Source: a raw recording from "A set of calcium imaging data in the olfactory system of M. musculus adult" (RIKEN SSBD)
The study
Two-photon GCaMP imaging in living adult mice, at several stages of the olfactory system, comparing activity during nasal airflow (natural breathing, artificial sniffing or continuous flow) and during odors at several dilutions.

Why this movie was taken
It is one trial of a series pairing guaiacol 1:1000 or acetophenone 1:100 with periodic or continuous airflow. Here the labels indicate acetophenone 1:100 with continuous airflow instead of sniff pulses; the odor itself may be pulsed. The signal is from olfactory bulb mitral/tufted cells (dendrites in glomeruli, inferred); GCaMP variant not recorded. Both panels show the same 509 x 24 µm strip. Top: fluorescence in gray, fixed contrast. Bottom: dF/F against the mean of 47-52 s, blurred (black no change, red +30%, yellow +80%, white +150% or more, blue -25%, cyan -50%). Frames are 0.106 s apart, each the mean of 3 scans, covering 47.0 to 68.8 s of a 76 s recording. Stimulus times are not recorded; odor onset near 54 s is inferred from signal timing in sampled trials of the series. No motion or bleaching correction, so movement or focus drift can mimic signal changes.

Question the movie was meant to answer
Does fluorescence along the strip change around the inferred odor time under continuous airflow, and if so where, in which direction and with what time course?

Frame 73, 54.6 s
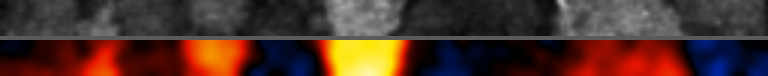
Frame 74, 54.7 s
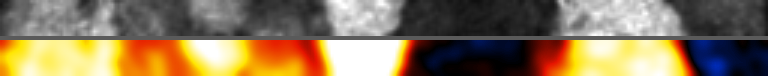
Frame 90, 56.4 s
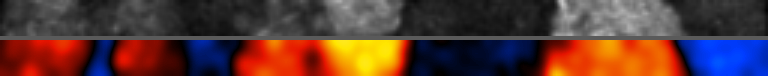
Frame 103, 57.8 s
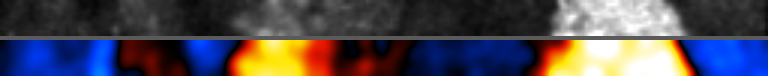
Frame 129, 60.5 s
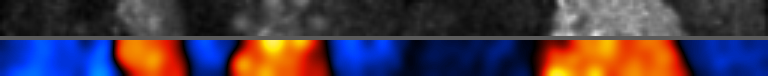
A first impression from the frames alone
The glomerulus that is brightest at rest loses its extra brightness after the odor, suggesting that much of its resting signal was tonic calcium. Seen: before the odor this glomerulus is clearly brighter than all its neighbours. From about 61.3 s to the end its raw fluorescence falls to about the level of the tissue beyond it, or below, so the resting ranking is lost. The sharp edge stays bright in place and the region beyond keeps or regains its brightness. Inference: denser indicator alone cannot explain the resting brightness, because expression cannot change in a second. A 30-40% loss lasting 8 s implies that a large share of resting fluorescence came from tonic calcium, possibly from airflow-driven or spontaneous firing that the odor episode switched off. This bears on the question left open in note 0. It also means that dF/F undershoot depth may report how much tonic activity each glomerulus had, rather than how strongly it is inhibited.

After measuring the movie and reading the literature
Glomerulus's resting glow is mostly switchable activity
In one mouse, the olfactory bulb glomerulus that glows brightest at rest lost well over a third of its glow, and about three quarters of its flicker, for at least 7 s after acetophenone in steady airflow (2 of 2 movies), so much of that glow was probably ongoing activity rather than extra dye.

The deciding tests cannot be run here: there is no calcium-insensitive channel, no receptor-axon recording, no airflow-free trial. What follows is one field of one animal, six movies.

A resting picture of the olfactory bulb shows glomeruli of unequal brightness: unequal indicator or unequal activity. Glomerulus H gives an informal test. Before acetophenone in steady air it is 1.3 times as bright as the tissue beyond it; from 61.5 s it is 0.62 times as bright and stays so to the end. This repeats in movie 18, so 2 of 2. H keeps 40% of rest in display units; dF/F with detector offset left in says a loss of 36-40%. Its flicker falls to 0.26 and 0.21 of rest, more than its brightness does; F and A behave likewise, C and E do not.

Focus change is unlikely for H. There is no lateral shift, neighbors keep fine texture (r 0.92-0.96), and movie 18 starts with H bright. The 'sharp edge' dims by itself and suggests slow drift.

Could processing create it? The three-scan averages, blur and fixed contrast act equally on all trials, and the effect is in gray and dF/F, so no. The unknown black level does change percentages, and the excerpt ends before recovery, so full recovery is inferred from the next file.

The best control is the other odor. After guaiacol, which barely excites H, H brightens to 1.16-1.27 (3 of 3), while A and F, excited by both odors, dim in 6 of 6. A large part of the resting light in these glomeruli is therefore probably calcium from ongoing activity. The cause of its loss, adaptation or inhibition, is untested.

Does undershoot depth report resting activity? Weakly. On dF/F, brighter domains undershoot more in movie 18 (rho -0.73) and perhaps 17 (-0.57), not in the other four; on gray ratios in none. Peak odor response relates more consistently (rho -0.53 to -0.97, p < 0.05 in 4 of 6), mean response hardly.

A lead remains. With periodic air (movie 20, n = 1) H is pulsing again within about 2 s of odor offset while A and F stay dim. But its late odor response was weaker there and its troughs stay near rest, so a smaller aftereffect may suffice.

The principle is known: basal glomerular activity is unequal and partly airflow-driven (PMC13116878), and GCaMP suppression depends on baseline (PMC6597857). New is only the single-trial collapse and its odor and airflow dependence. The source paper could not be read.

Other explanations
1. Focus shift or movement (about 0.04 for H): against, neighbors' texture is preserved, the fall is odor-specific and H is bright again in movie 18. Slow axial drift may explain the edge line, which fades across files.
2. Bleaching (about 0.02): against, H is restored in the next file and rises after guaiacol.
3. Display scaling, averaging or excerpting (about 0.02): see full report; affects only the percentage.
4. Inhibition within or between glomeruli as the cause of the silence (about 0.35; compatible with tonic calcium): in movie 20 H pulses to 0.40 by 61.8-62.4 s and later to 0.48, against about 0.39 before, which argues against strong inhibition, but under another airflow mode.
5. Receptor adaptation, hyperpolarization or residual odor block (about 0.5): fits the relation to peak odor response; untested.
6. Airflow stops after the odor in continuous trials (about 0.08): H rises and fluctuates after guaiacol under the same label (movies 21, 22), against it; no airflow trace.
7. Active calcium extrusion below usual rest, or indicator nonlinearity (about 0.12): not excluded; either could exaggerate the lost brightness or flicker.

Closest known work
Nearest: PMC13116878 (opened; Fink et al. 2026): awake mice, ratiometric Twitch-2B; glomeruli differ stably in basal calcium, lowered by TTX, OSN ablation, nostril plugging, anesthesia and cholinergic block. Same: unequal resting signal reflects tonic, partly airflow-driven activity. Left as new here: a within-trial collapse of resting brightness after an odor, and its difference between odors and airflow modes in one field.
PMC6597857 (opened): detectability of GCaMP suppression in mitral/tufted cells depends on baseline activity, which already states the general form of the first reader's dF/F caution. Differs: inhalation-linked suppression in single cells.
PMC8059884 (opened): suppressive mitral/tufted calcium responses usually accompanied by reduced glutamate input. Differs: not about resting brightness after odor.
PMC3610170 (opened): GCaMP2 resting fluorescence higher awake than anesthetized, attributed to spontaneous activity.
PMC4585128 (opened): glomerular habituation traced to reduced peripheral input; measures later responses, not resting level.
PMC3578271 (opened): inhibited and OFF juxtaglomerular cells; no spontaneous glomerular transients with synthetic dye under anesthesia, which goes against general tonic glomerular signals in that state.
PMC11908152 (opened): suppression of mitral/tufted glomeruli during odor.

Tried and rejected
My first version said resting brightness never predicts undershoot; repeating the test on dF/F showed a relation in movie 18 and a trend in 17, so that is withdrawn. Constant bright edge as a focus reference: rejected, it dims itself. Lateral motion, duplicated frames, bleaching as causes for H: rejected. A 0.6 s rhythm before odor in the continuous movies: absent (power share 0.03-0.18 in H against 0.94-0.95 in periodic movies), so airflow labels look right, while the odor response pulses in both. First script failed on a missing module. Ten searches found no report of this odor-by-airflow difference.

